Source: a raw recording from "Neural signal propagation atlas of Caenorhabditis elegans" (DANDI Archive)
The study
The authors stimulate single head neurons one at a time, usually about every 30 s, in immobilized but awake worms while imaging calcium across the head. They ask how activity propagates between neurons and how this compares with the anatomical wiring.

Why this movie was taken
It is one excerpt of many recordings made for the atlas, not chosen for what it shows. The animal is a young adult, wild-type background (AML462), with nuclear GCaMP6s (brighter when calcium is higher) and the light-activated actuator GUR-3/PRDX-2 throughout its neurons. Small spots are neuronal nuclei; much larger blobs are probably not neurons. Left: fluorescence. Right: change from the first 7 s, orange up, blue down, saturating at ±100%, each frame averaged with the one before. Two-photon pulses were aimed at two unidentified neurons, at 7.4-7.9 s (47% from left, 55% from top of each panel) and 38.1-38.6 s (22%, 68%). A drawn ring marks the aim from 3 s before each pulse, red during it. Each frame is a maximum projection of about 25 planes, so depth is lost; 2 volumes/s, 59 s. Motion and bleaching are uncorrected: movement gives paired orange and blue edges, and a flash only during a pulse can be laser artefact. Scale not recorded; view may be rotated or mirrored.

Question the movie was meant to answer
Does calcium change in the targeted neuron or in other neurons around each pulse, and if so where, when and in which direction?

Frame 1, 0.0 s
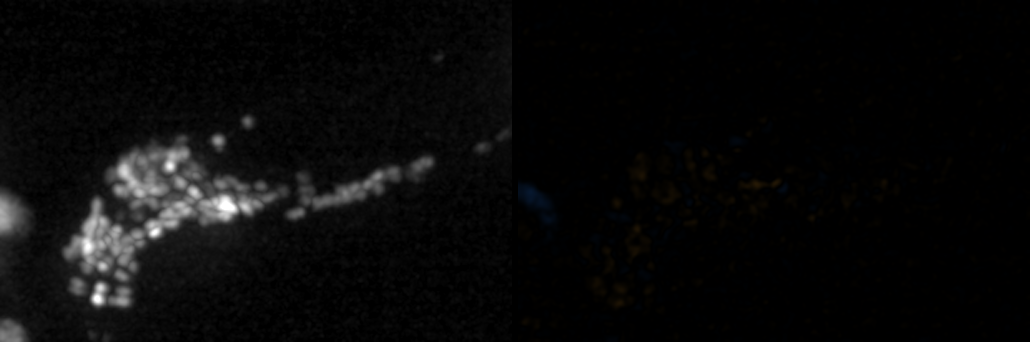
The head nervous system of *C. elegans* is a compact network of roughly 180 to 200 neurons, whose cell bodies sit in ganglia around the pharynx and send processes into the nerve ring, where most of their synapses and gap junctions lie. Because GCaMP6s is confined to nuclei, the wiring is invisible here and each spot reports one neuron's calcium, somewhat smoothed and delayed. The two crowded groups joined by a band of nuclei are probably ganglia in front of and behind the nerve ring, and the single-file chain leading away is probably ventral cord motor neurons. Worm neurons often signal with graded potentials, and voltage-gated channels turn depolarization into calcium entry.

GUR-3/PRDX-2 will let light depolarize one chosen neuron, first near where the ganglia taper toward the chain, later in the other group. Followers could rise through excitatory synapses, gap junctions or released peptides, or fall through inhibition.

For now no neuron has been stimulated. Calcium lies close to its early average, with only weak, scattered rises and dips that are probably spontaneous activity, noise or slight movement. Bright nuclei need not be active ones, since reporter expression and overlap in the projection also set brightness. The dimmer patch at the edge belongs to a large, probably non-neuronal body.

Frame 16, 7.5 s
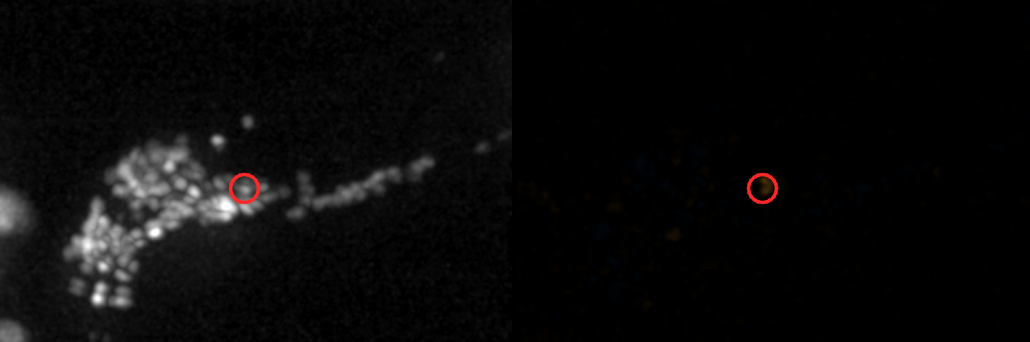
The first targeted neuron is now receiving its light pulse, but the sudden brightening at the target is more likely laser light than calcium. The glow appears within a single volume and fills most of the ring, wider than one nucleus, and in other recordings of this dataset targets commonly flash in the same way during a pulse. GUR-3/PRDX-2 should depolarize the cell and open voltage-gated calcium channels; in other work, pharyngeal I2 neurons lose their light response without this peroxiredoxin (PMC9521893). Calcium must still reach the nucleus and bind a slow sensor, so a true response need not be visible yet, and only a rise that outlasts the pulse would show one.

No follower neuron stands out. Before the pulse the ganglia showed only faint rises and dips that did not persist, and some were paired as expected from slight movement. A weak bright spot in the band between the ganglia is no larger than that flicker.

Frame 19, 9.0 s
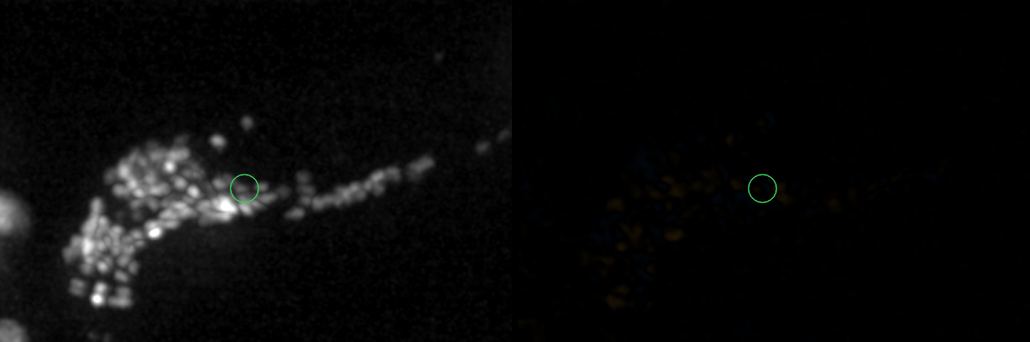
The targeted neuron keeps a small, fading signal after the light goes off, so a brief calcium response is possible but not established. Most of the flash has gone by 8.0 s, leaving a compact glow on one off-centre nucleus inside the ring. That nucleus is about 65% brighter than in the 3 s before the pulse at 8.0 s, 45% at 8.5 s and 25% at 9.0 s. Light confined to the pulse cannot explain such a tail, but the nucleus had dimmed just before the pulse and several others brighten by up to about 30% in the same volumes, so sampling flicker could exaggerate it. In other recordings of this dataset most targeted neurons build up calcium only over several seconds, so a weak signal now does not show that stimulation failed.

Elsewhere, weak rises dot the band and the ganglion farther from the target, with fainter dips among them. Many nuclei changing together by small amounts fits a slight change in sampling better than synaptic spread, although a diffuse, weak network response is not excluded. The spot in the band has persisted, but it was already present during the pulse and cannot be assigned to the stimulus.

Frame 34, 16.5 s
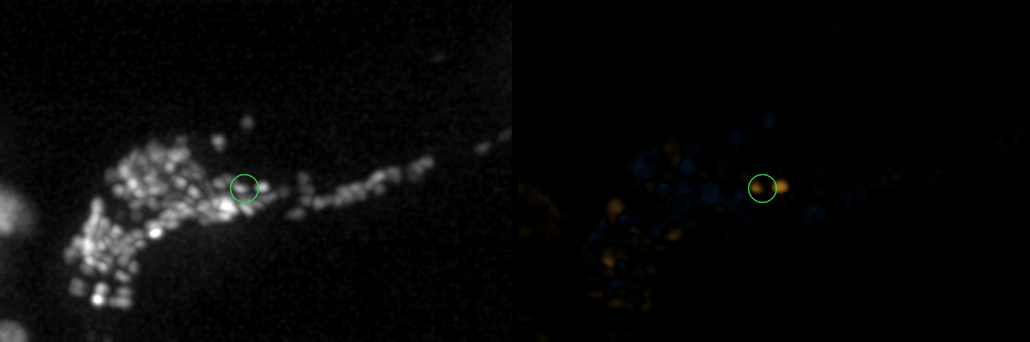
The head network is leaving its quiet state, with some neurons gaining calcium and others losing it from about 5 s after the pulse. At the target site, the neuron just outside the ring on the ventral cord side begins to climb at about 12.5 s; the off-centre nucleus inside the ring starts within about a second of it and is clearly raised by 15.5 s. A far-ganglion neuron also starts to rise, while two neurons in the nearer ganglion begin to dim, one by about a third at 16.5 s. These changes are confined to single nuclei without an opposite edge beside them, so they are more likely real calcium changes than movement.

The delay does not rule out direct activation, because in other recordings of this dataset most targeted neurons climb over several seconds after the light. But the ringed cell is not clearly first, so the pulse may have activated it, tipped the network into a new state, or coincided with a spontaneous transition. The dimming cells may be inhibited or may simply lose excitation, which calcium alone cannot distinguish. Another neuron, at the end of the far ganglion facing the nearer one, is raised by about 40% from 14 s.

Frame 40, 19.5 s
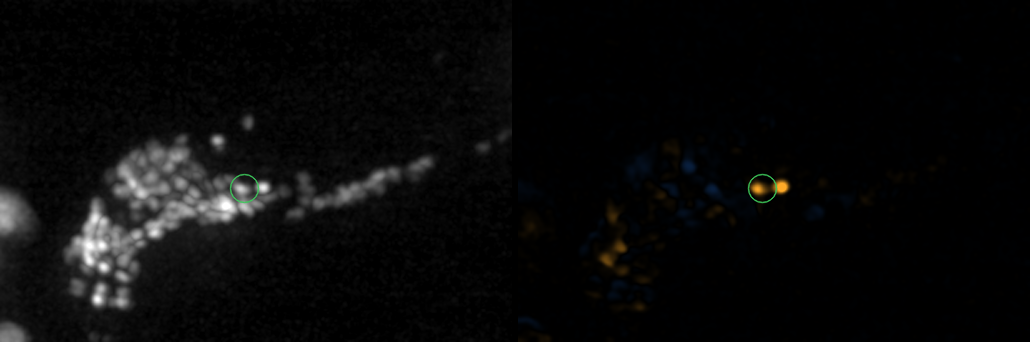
The network is dividing into rising and falling neurons. The pair at the target site keeps accumulating calcium and reaches about two and a half to three times its early level by 19.5 s, which suggests sustained depolarization with calcium entry outpacing clearance. The far-ganglion neuron climbs to about 1.5 to 1.8 times its early level, and a close neighbour begins to follow from about 18 s.

Other neurons move the opposite way over the same seconds. Two nuclei in the nearer ganglion fall to about 60 to 65% of their early level, and a very bright neuron in the band, which had been slightly raised, drops steadily from about 17.5 s to near or below its early average. Calcium is probably being cleared as these cells repolarize, through inhibition or loss of excitation. In other whole-head recordings, AVA command neurons and RME motor neurons hold long, opposed activity states (PMC13661047); the cells here are unidentified, but a shared switch of that kind could explain the pattern. It could have been triggered by the pulse or arisen spontaneously.

Paired rises and dips around the far ganglion still point to some tissue shift, though it cannot produce these compact, opposite changes.

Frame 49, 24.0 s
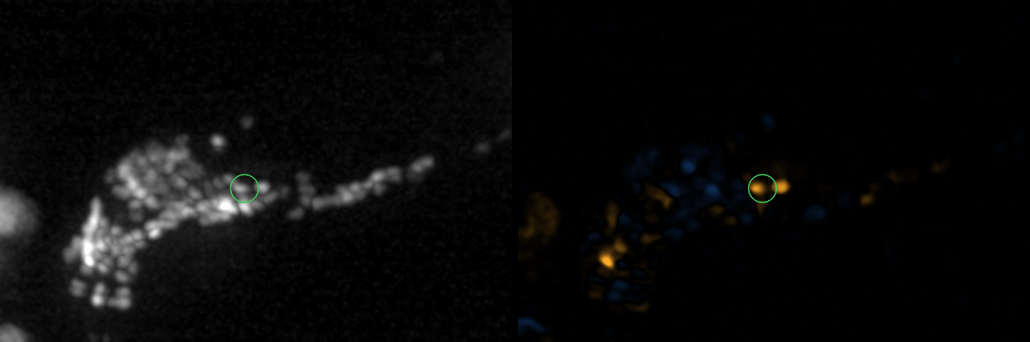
The active neurons are settling into a high plateau while their opposites stay low. The pair at the target site reaches about three times its early level, the cell inside the ring catching up with its neighbour by about 21 s, and both stay near that level to 24 s. Calcium entry and clearance are probably close to balance. Their dimmer look at 24.0 s falls within the flicker between volumes, so it does not show recovery.

In the far ganglion, the leading neuron jumps to over twice its early level between 19 and 20.5 s and holds it; its neighbour rises to about 1.75 times. A neuron in the nearer ganglion and one partway along the ventral cord also climb gradually, by about a third to 40%. Two other nearer-ganglion nuclei sink to about half their early level, and the band neuron and a nucleus at the head end of the cord also fall. Compact rises and falls running side by side make a shared change of network state likelier than focus drift or a chain of followers. The switch began about 5 s after the pulse, so it may have been triggered by it or be spontaneous.

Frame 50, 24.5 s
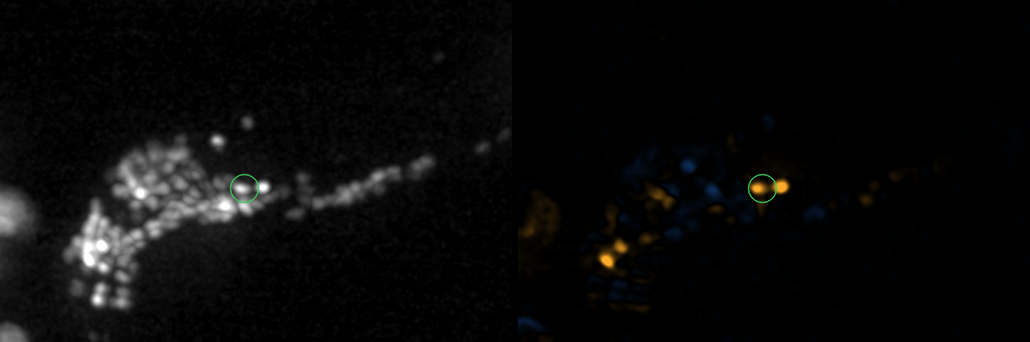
The active neurons are keeping their calcium high, and nothing in this volume shows a new volley of input. The pair at the target site brightens from about twice to more than three times its early level within half a second, and single nuclei in both ganglia jump beside neighbours that change little. Nuclear GCaMP6s usually cannot rise that fast in so many cells, and the head does not visibly shift with the jump, so the depth sweep has more likely sampled these nuclei better than in the volume before. A brief shared drive is not excluded.

Beneath this flicker, the network state persists. In the far ganglion the second compact nucleus, beside the leading neuron, has been climbing since about 18 s. One nearer-ganglion neuron stands out as it continues its gradual rise, while two others remain at about half their early level. A weaker rise partway along the ventral cord also continues, which suggests that some motor neurons share the change.

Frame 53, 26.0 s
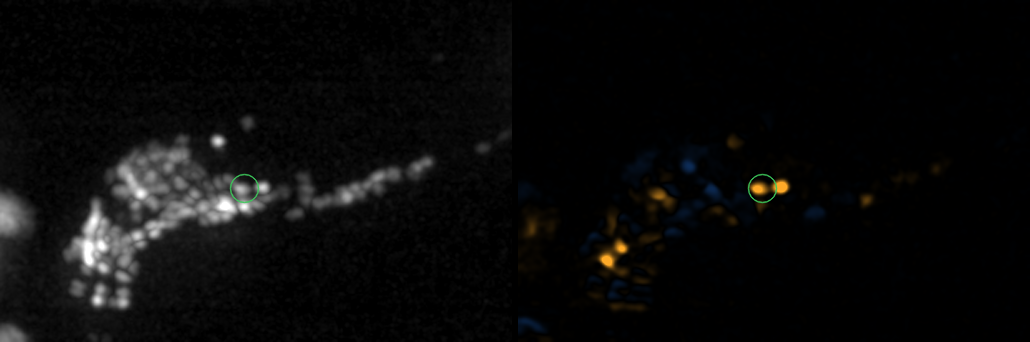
The active neurons are mostly holding calcium at a plateau rather than starting new responses. In the change map, which averages successive volumes, the pair at the target site stays strongly above baseline through 26.0 s, as do the leading neuron in the far ganglion and its neighbour. Continued entry balanced by clearance would produce this plateau, though slow unbinding from GCaMP6s could also prolong it.

The raw brightness of many of these nuclei instead falls and recovers on alternate volumes. Calcium cannot plausibly swing in step in so many cells that fast; uneven depth sampling probably catches them differently from one volume to the next.

The state is still spreading slowly in a few places. A neuron in the nearer ganglion keeps climbing and is about 60% above its early level, a neuron partway along the ventral cord is also raised, and the isolated neuron beside the nearer ganglion is beginning to brighten. Two other nearer-ganglion nuclei remain at about half their early level. These opposed, lasting changes are probably real, but they cannot be traced from the first target cell by cell.

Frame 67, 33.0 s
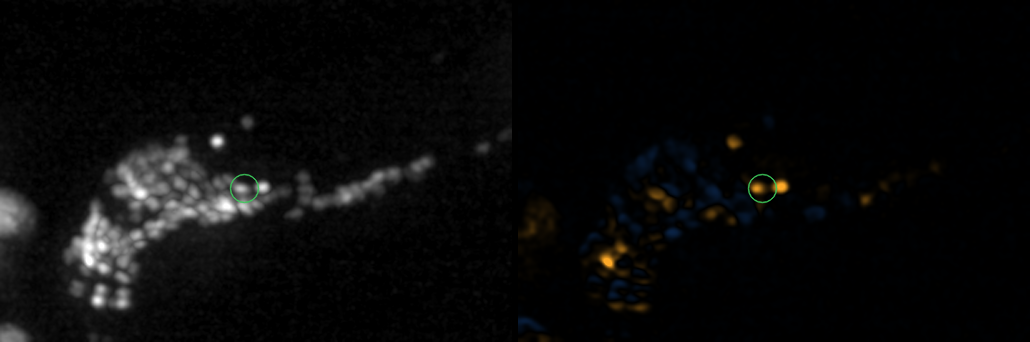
The shared network state begins to break up, and its members leave it at different rates. The cell inside the ring stays high until about 29.5 s, then weakens through 33.0 s, while its neighbour on the ventral cord side remains strong. The pair therefore probably shares some drive but differs in input strength, excitability or calcium clearance. Saturation could hide an early decline in the neighbour, however, and the two need not be coupled.

In the far ganglion, the weaker neuron starts to fade by 32 to 33 s while the leading one stays at more than twice its early level. A nearer-ganglion neuron that had climbed since about 20 s peaks near 28 to 30 s at almost twice its early level, then eases. A neuron partway along the ventral cord peaks at about one and a half times. Their opposites turn at the same time: the two dimmed nearer-ganglion nuclei reach about half their early level, then begin to recover from about 30 to 31 s, as if inhibition were lifting or excitation returning. The isolated neuron beside the nearer ganglion brightens gradually and keeps its gain. No pulse falls in this interval, so these are ongoing dynamics.

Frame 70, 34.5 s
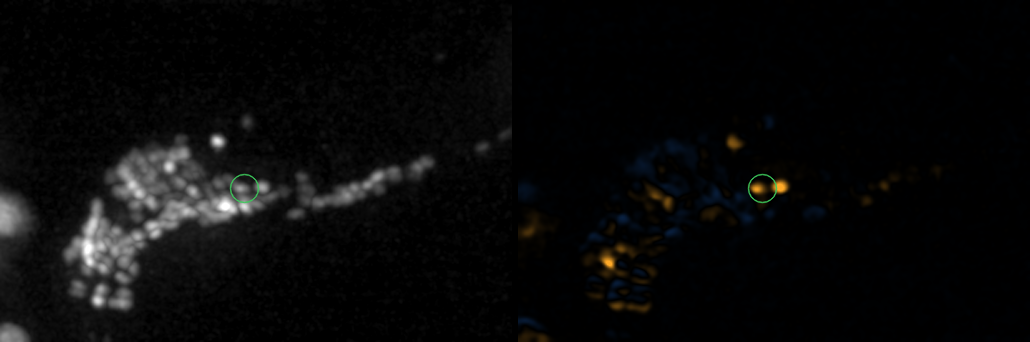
The network is returning toward its earlier pattern, although several neurons remain raised. The pair at the target site keeps calcium well above the early average, but the cell inside the ring goes on falling on average; its firmer look at 34.0 s is a single bright volume, not renewed entry. The leading far-ganglion neuron has also begun to decline from about 33 s, and its neighbour and the active nearer-ganglion neuron are lower than at their peaks. Calcium clearance is probably overtaking entry in these cells, while the isolated neuron beside the nearer ganglion stays about 50% raised.

The opposing cells recover together. One nearer-ganglion nucleus climbs from about half its early level at 30 s to around 90% at 34.0 to 34.5 s, and a second one in the same ganglion follows it to about 80%. The band neuron has not turned yet and stays near 60%, so recovery is not simultaneous everywhere. Striped rises and dips strengthen around the far ganglion, as movement would produce.

No new pulse has arrived, so the second stimulus will probably meet a network that is still in transition.

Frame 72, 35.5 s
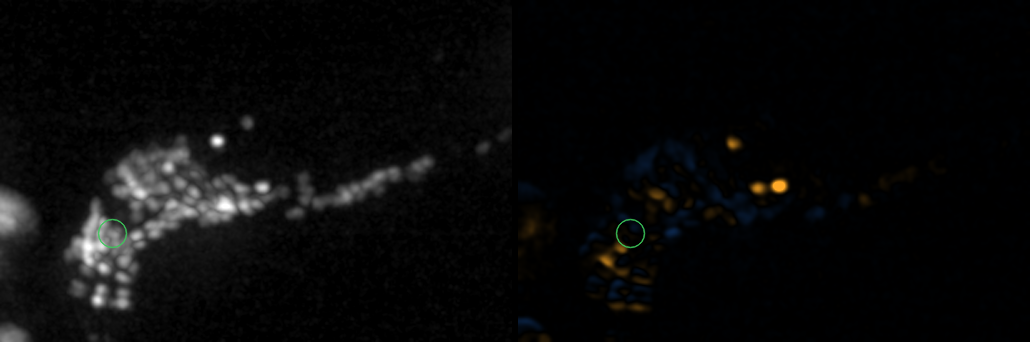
The second target has not been stimulated yet, and its calcium appears quiet. The aim now rests at the edge of the far ganglion facing the band, on dim, overlapping nuclei whose GCaMP6s signal is near or slightly below the early average. This is a useful baseline, because a lasting rise after the pulse would be easy to see, although overlap could hide which cell responds.

The network around it is still changing. The pair near the first target stays raised, with the cell inside the ring weaker. In the far ganglion, the leading neuron's rise continues to weaken, so clearance is probably overtaking entry. It lies close to the new aim, so its continuing change could be mistaken for a response.

Two nearer-ganglion neurons that had dimmed to about half remain near 80 to 90% of their early level despite flicker between volumes, so their calcium has largely recovered. The band neuron stays low, at about 60%.

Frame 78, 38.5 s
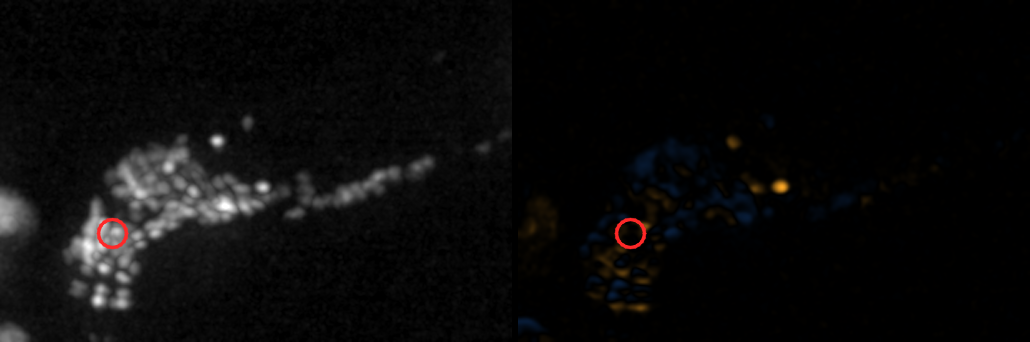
The second target neuron is now receiving its light pulse, but its calcium shows no convincing rise yet. The raw signal inside the ring brightens suddenly at 38.5 s, well above its level in the preceding seconds, so the flash belongs to the pulse. Laser light explains it better than calcium, because nuclear GCaMP6s usually rises slowly and targets in other recordings of this dataset commonly flash the same way. The change map stays near baseline inside the ring, with only a faint rise at its edge toward the band. GCaMP6s lag could still hide an early response, so the next few seconds matter.

The older activity was already subsiding before the pulse. The leading far-ganglion neuron is down to about a third above its early level by 38 s, and the isolated neuron beside the nearer ganglion gradually loses part of its rise. The first pair also weakens, the cell inside the first ring most. Clearance is probably overtaking calcium entry, so these declines cannot be attributed to inhibition by the pulse. The two nearer-ganglion neurons that had dimmed are by now close to their early level, while the band neuron is still about 40% below.

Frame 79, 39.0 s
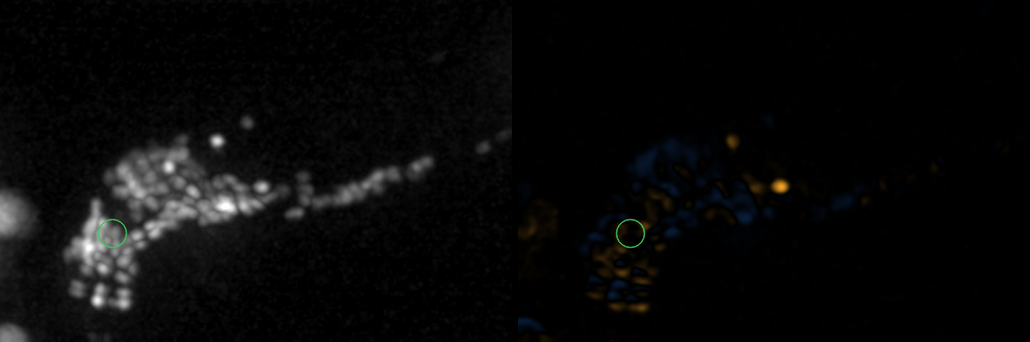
The second target neuron has not held any calcium rise in the first volume after its pulse. The brightening inside the ring at 38.5 s is gone by 39.0 s, and the change map stays near baseline there. Nuclear GCaMP6s cannot normally release calcium and dim that fast, so laser light explains the flash better than a brief calcium transient. A slower response is still possible: the light ended only about 0.4 s ago, and in other recordings of this dataset most targeted neurons lose the flash within a volume or two and then climb over several seconds.

No follower neuron stands out either. The ventral-cord-side cell near the first target remains strongly raised, and the isolated neuron beside the nearer ganglion keeps a weaker rise, both carried over from before the pulse. The two nearer-ganglion neurons that dimmed earlier are back near their early level and the band neuron remains low, much as just before the light. Neither excitation nor inhibition has visibly spread.

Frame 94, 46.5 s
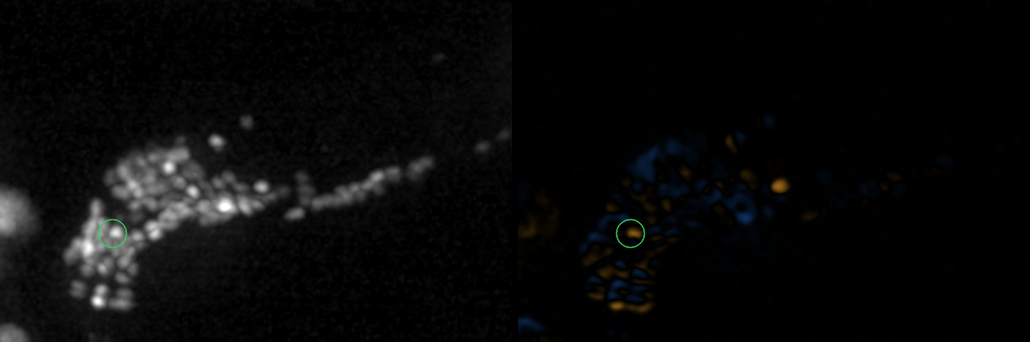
A neuron at the second target site is now raising its calcium, about 6 s after the pulse. The nuclei inside the ring stay near baseline through 44.5 s; then one steps up to about one and a half times its early level by 45.0 s and is still bright at 46.5 s, when the change map shows a compact rise. Its persistence and confinement to one nucleus make calcium entry likelier than laser light or sampling flicker, though overlap in depth leaves its identity uncertain.

Such a delay fits slow activation by light: in other recordings of this dataset most targeted neurons rise over several seconds, whereas few untargeted ones do so in the same period. This cell is therefore probably a slow responder, perhaps crossing a threshold, given how abruptly it rises. One trial cannot exclude coincidence.

Two other neurons are also gaining. The band neuron recovers gradually from about 60% toward 85% of its early level, and one at the end of the far ganglion facing the nearer one rises by about a third. Both start before the ringed cell's step, near the time of the pulse, so they are not its followers. The ventral-cord-side cell and the isolated neuron weaken gradually.

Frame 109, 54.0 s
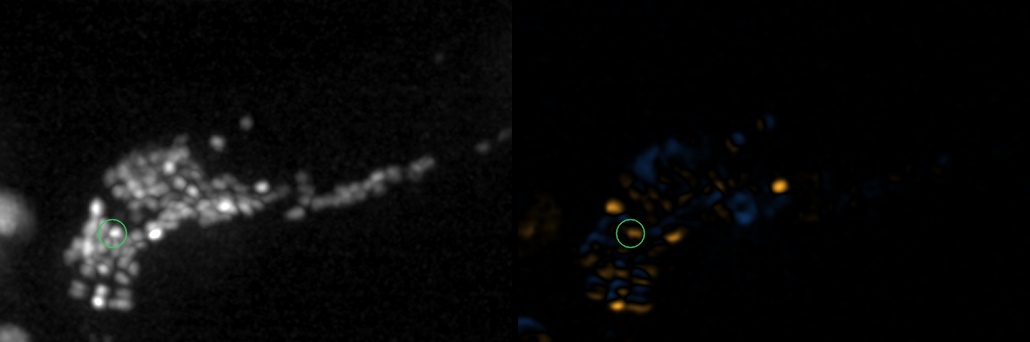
Two more neurons reach high calcium near the second target, while the ringed cell holds its rise through 54.0 s, which points to sustained calcium entry. The band neuron climbs back past its early level at about 49 s and becomes one of the brightest nuclei, some 15 to 20% above that level. The neuron at the end of the far ganglion facing the nearer one steepens its rise from about 49 s and has roughly doubled by 54.0 s. Both changes are compact and outlast the volume-to-volume flicker.

They are unlikely to follow the ringed cell, because both had begun climbing gradually before it stepped up at 45 s. The band neuron is also the cell that fell from about 17.5 s and stayed low until the late 30s, so much of its rise is recovery from that dip, and the far-ganglion neuron likewise had an earlier rise that faded. Recurring spontaneous activity or a common drive is therefore the simpler reading, although the second pulse could have helped.

The isolated neuron has lost its rise. The ventral-cord-side cell stays raised at about twice its early level or more, so it has not continued to weaken.

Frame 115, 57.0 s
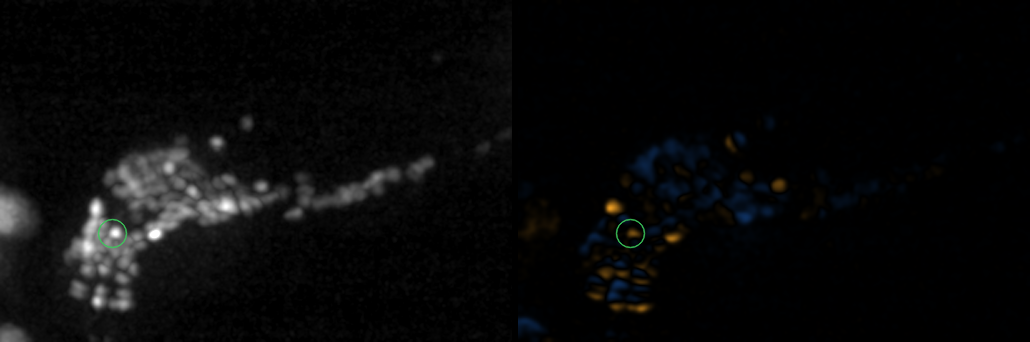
The long-active neuron on the ventral cord side of the first target may be starting to lose calcium, but unevenly. Its nuclear GCaMP6s signal dips sharply at 55.5 s, returns to about twice its early level at 56.0 s, and is nearer 1.4 times at 57.0 s. The swings are too fast for nuclear calcium and resemble the sampling flicker seen throughout, so only the lower average suggests waning drive and clearance outpacing entry, after more than 40 s raised. Many nuclei in the nearer ganglion and band also look slightly dimmer at 57.0 s, and a neuron at the far ganglion's outer tip fades amid movement stripes, which fits a small change in sampling.

The neurons near the second target stay raised through the flicker: the ringed cell at about one and a half times its early level, the band neuron about 20% up, and the far-ganglion neuron facing the nearer ganglion at about twice. Sustained calcium entry would explain this. A weak spot by the first target at 57.0 s is too brief to interpret. None of these changes is tied to a pulse, and the declines are not evidence of inhibition.

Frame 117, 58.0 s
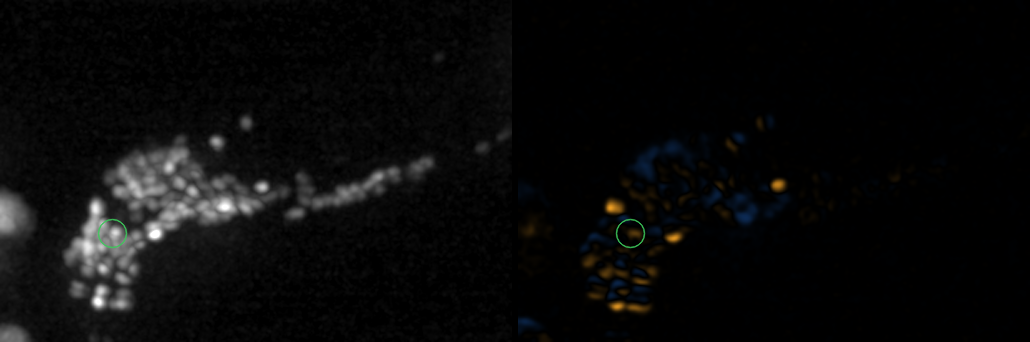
The long-active neuron on the ventral cord side of the first target is still active. Its nuclear GCaMP6s signal is back above twice its early level at 58.0 s after two low volumes. The far ganglion's outer-tip neuron also regains brightness and the nearer ganglion looks less dim, so a change in sampling explains the swing better than renewed calcium entry.

The ringed neuron at the second target looks dimmer than at 57.0 s, but it stays within the range of its flicker since 47 s, so its calcium is probably unchanged. The band neuron and the far-ganglion neuron facing the nearer ganglion stay strongly raised. The weak spot by the first target has vanished and was probably not a response.

The rises near both targets began about 5 to 6 s after each pulse. Slow activation is likely enough to take seriously, because most targeted neurons in other recordings of this dataset rise over several seconds. Yet the first came with a change in many neurons at once, so two single trials cannot establish what the light evoked or how it spread.

